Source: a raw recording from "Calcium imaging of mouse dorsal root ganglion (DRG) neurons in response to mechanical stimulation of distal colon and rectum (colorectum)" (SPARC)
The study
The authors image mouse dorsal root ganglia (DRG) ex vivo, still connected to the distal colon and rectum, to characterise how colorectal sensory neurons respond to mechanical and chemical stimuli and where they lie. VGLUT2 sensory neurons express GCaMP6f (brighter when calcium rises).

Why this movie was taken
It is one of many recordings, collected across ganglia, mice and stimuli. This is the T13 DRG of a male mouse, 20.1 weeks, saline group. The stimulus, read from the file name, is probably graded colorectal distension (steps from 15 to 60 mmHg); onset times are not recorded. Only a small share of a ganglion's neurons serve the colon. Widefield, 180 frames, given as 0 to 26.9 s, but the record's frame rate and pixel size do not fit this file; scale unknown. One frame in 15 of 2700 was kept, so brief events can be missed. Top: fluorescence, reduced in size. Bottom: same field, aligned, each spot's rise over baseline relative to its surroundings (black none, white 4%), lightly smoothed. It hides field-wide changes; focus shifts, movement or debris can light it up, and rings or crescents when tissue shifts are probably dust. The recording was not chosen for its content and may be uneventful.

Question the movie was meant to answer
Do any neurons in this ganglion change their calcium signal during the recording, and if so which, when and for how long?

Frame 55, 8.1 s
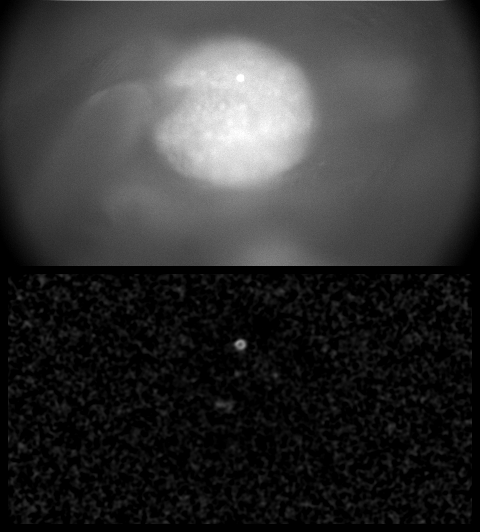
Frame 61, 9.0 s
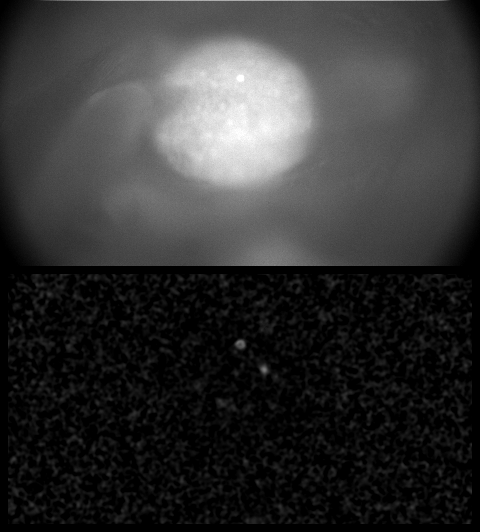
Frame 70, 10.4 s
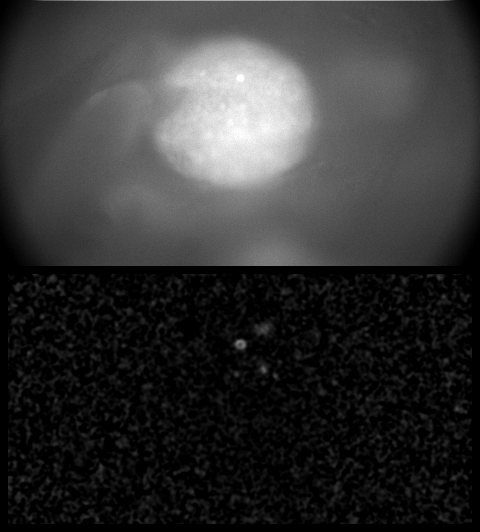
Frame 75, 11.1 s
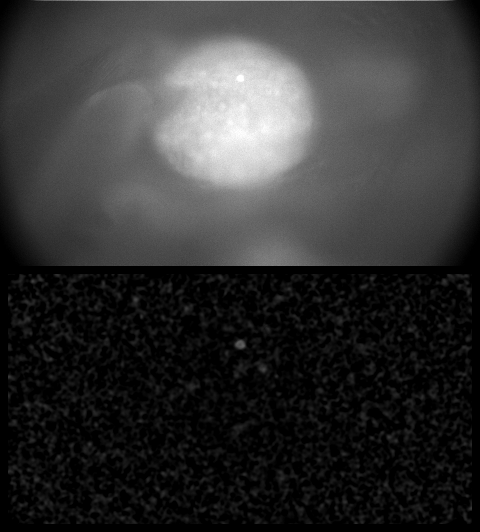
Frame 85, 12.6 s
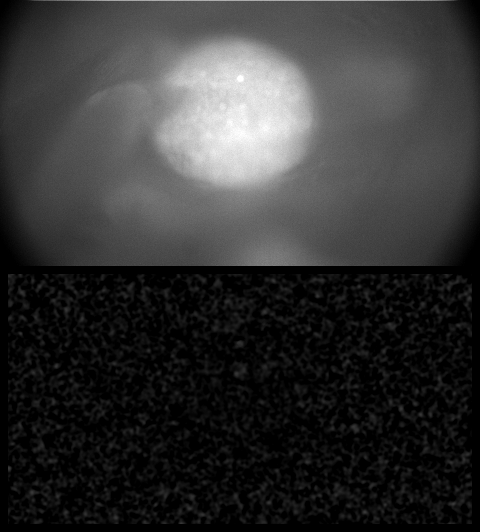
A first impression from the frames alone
Two speeds of calcium loss in one neuron: long high state, slow decline, and fast bursts riding on it. Seen: the soma starts saturated, begins to fall at about 8 s and keeps losing raw fluorescence until it almost merges with its surroundings. On that fall ride abrupt refills that each clear in roughly 1.5 to 2 s of labelled time. One clearance rate cannot easily give both courses. Established: sensory neurons sequester large calcium loads in mitochondria and release them slowly, giving a plateau that ends when the store empties. Inference: the soma may be unloading such a store, with the bursts cleared mainly by plasma membrane and ER pumps. Alternatives are tonic firing that tapers off, or a stressed cell regaining calcium control. Saturation hides whether the early state was flat.

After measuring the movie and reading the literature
One bright neuron dims slowly between brief flashes
One very bright sensory neuron holds a steady high calcium signal, loses it in stages, and brightens again three times; at least one of the last two flashes fades several times faster than the slow loss, so some calcium probably keeps entering or being released, from a source the movie cannot identify.

What cannot be settled comes first: spikes, mitochondrial calcium, drugs, membrane integrity and stimulus times were not recorded. The source of the calcium is untested, and everything below concerns one neuron in one movie.

The brightest neuron of this ganglion really does change its calcium signal through most of the recording. Its centre is clipped, so I used unclipped rim pixels and an amplitude fitted only from unclipped pixels; the method recovers known signals through simulated clipping. The signal is flat for about 33 frames, falls in stages and ends near a fifth of its starting amplitude. Three rises interrupt it, one gradual and two abrupt. Other parts of the ganglion do not fall with it, and drift and focus are excluded.

After the two abrupt rises the signal drops with a time constant of 6-9 sampled frames to a floor near 0.37. In the outermost unclipped ring only one of these two decays is resolved, and after the gradual rise the decay is slower. The slow part is not one smooth unloading. It stays near 0.40 from about frame 85 to 146, with small slopes and a dip before each abrupt rise, and then falls about four times faster although the level is lower. A fixed clearance rule without input cannot do that, whatever the shape of the indicator curve.

So the reader's statement that one clearance rate cannot give both courses fails once calcium keeps arriving. One ordinary rate with a steady, then falling, input fits better than a passively emptying store, and two other cells clear at similar speeds. Continuing input is the best reading, about 65%. Its source is inferred, not seen. Tonic firing is plausible, because firing lifts the baseline in this preparation. But irregular firing is rejected by the smoothness of the shelf, and only quite regular firing at about 5 Hz or faster survives, or faster still on the labelled clock. A leak, or a mitochondrial set-point that ends when its load is gone, would be smooth too; my passive store models do not exclude the latter.

Keeping one frame in 15 cannot make the slow fall, but it hides single spikes and can make a rise look abrupt. Four other recordings, at other focal planes, do not show the pattern. The nearest known result is the mitochondrial shoulder in DRG neurons (PMC3481352). What is left as new is the combination in one cell. I did not find it in the parts of the source paper I read, whose band-pass filtering and fast-rise criterion would not score it.

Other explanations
1. Mitochondrial or other store unloading, about 20%. For: smoothness; a shoulder is read as mitochondrial buffering in DRG neurons (PMC3481352). Against: passive store models fit worse, and the faster fall at a lower level is not first-order emptying. Not excluded: mitochondria are known to hold a set-point plateau that ends when the load is gone (established knowledge), a threshold behaviour that my passive models do not represent.

2. Non-spiking entry or a stressed cell regaining control, about 25% (part of the 65%). For: smooth, very bright at start, excised tissue. Against: abrupt rises show it is still excitable; no integrity marker.

3. Indicator saturation shaping frames 1-63: likely as a contributor; that stretch cannot be read as a calcium rate. It cannot make the shelf (state test).

4. Bleaching, focus, motion or lamp as the whole cause: under 3%.

5. Camera clipping or my estimator: excluded for the shelf and decays by unclipped rings and simulation.

6. Distension as trigger of the bursts or shelf: untestable; field flickers with about 41-frame spacing look like illumination and do not match the roughly 30-frame spacing of the rises. This is a trigger, compatible with any mechanism above.

Remaining unknown: about 12%.

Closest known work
Nearest: PMC3481352 (opened, passages): dissociated DRG neurons; a shoulder or plateau on the falling limb is read as mitochondrial buffering and was one of two reasons for excluding 25% of neurons. Same: slow shelf after a load. Differs: single K+-evoked transients, measured [Ca2+], no bursts on the shelf.

PMC7991386 (opened, passages): same preparation; stimulation above 0.5 Hz lifts baseline; single-spike transients about 1.3 s; at 4 Hz most are unresolved. Differs: imposed trains, no spontaneous staged fall.

PMC6709205 (opened, passages): GCaMP6s in PV+ DRG neurons; more than 50 spikes gave a plateau in the decay or a change of slope in the rise; second-order exponential decay. Differs: evoked, large PV neurons.

PMC11017743 (opened, passages): nerve lidocaine silences most spontaneous transients and reveals the true baseline. Differs: inflamed L4, no clearance analysis.

PMC6513768 (opened by word search only; nothing relevant returned).

Left as new: only the combination in one neuron, a shelf that survives two bursts and then steps down.

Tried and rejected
- Core brightness: clipped, replaced by unclipped pixels.
- My earlier statement that regular firing at about 4 Hz fits: withdrawn, it passes through aliasing.
- Calling the shelf flat: softened, slopes in A are small but non-zero.
- Non-negative deconvolution as proof of one rate: rejected, too flexible; replaced by explicit models and the state test.
- Frame-to-frame noise as a spike signature: no excess (soma 0.42-0.60, controls 0.59-0.62). The low-frequency version does detect a burst (0.026 against 0.0064).
- Stimulus times from field flickers: rejected.
- Treating the lyr2_1 cell as the same neuron: unproven.
- Projection, averaging, excerpting: I used the raw-fluorescence panel, not the rise-over-baseline panel. Spatial reduction and clipping do not create the shelf. Keeping 1 frame in 15 cannot create the slow fall, but it can hide single spikes, make fast regular firing look smooth, and make a rise spread over up to 15 raw frames look abrupt.

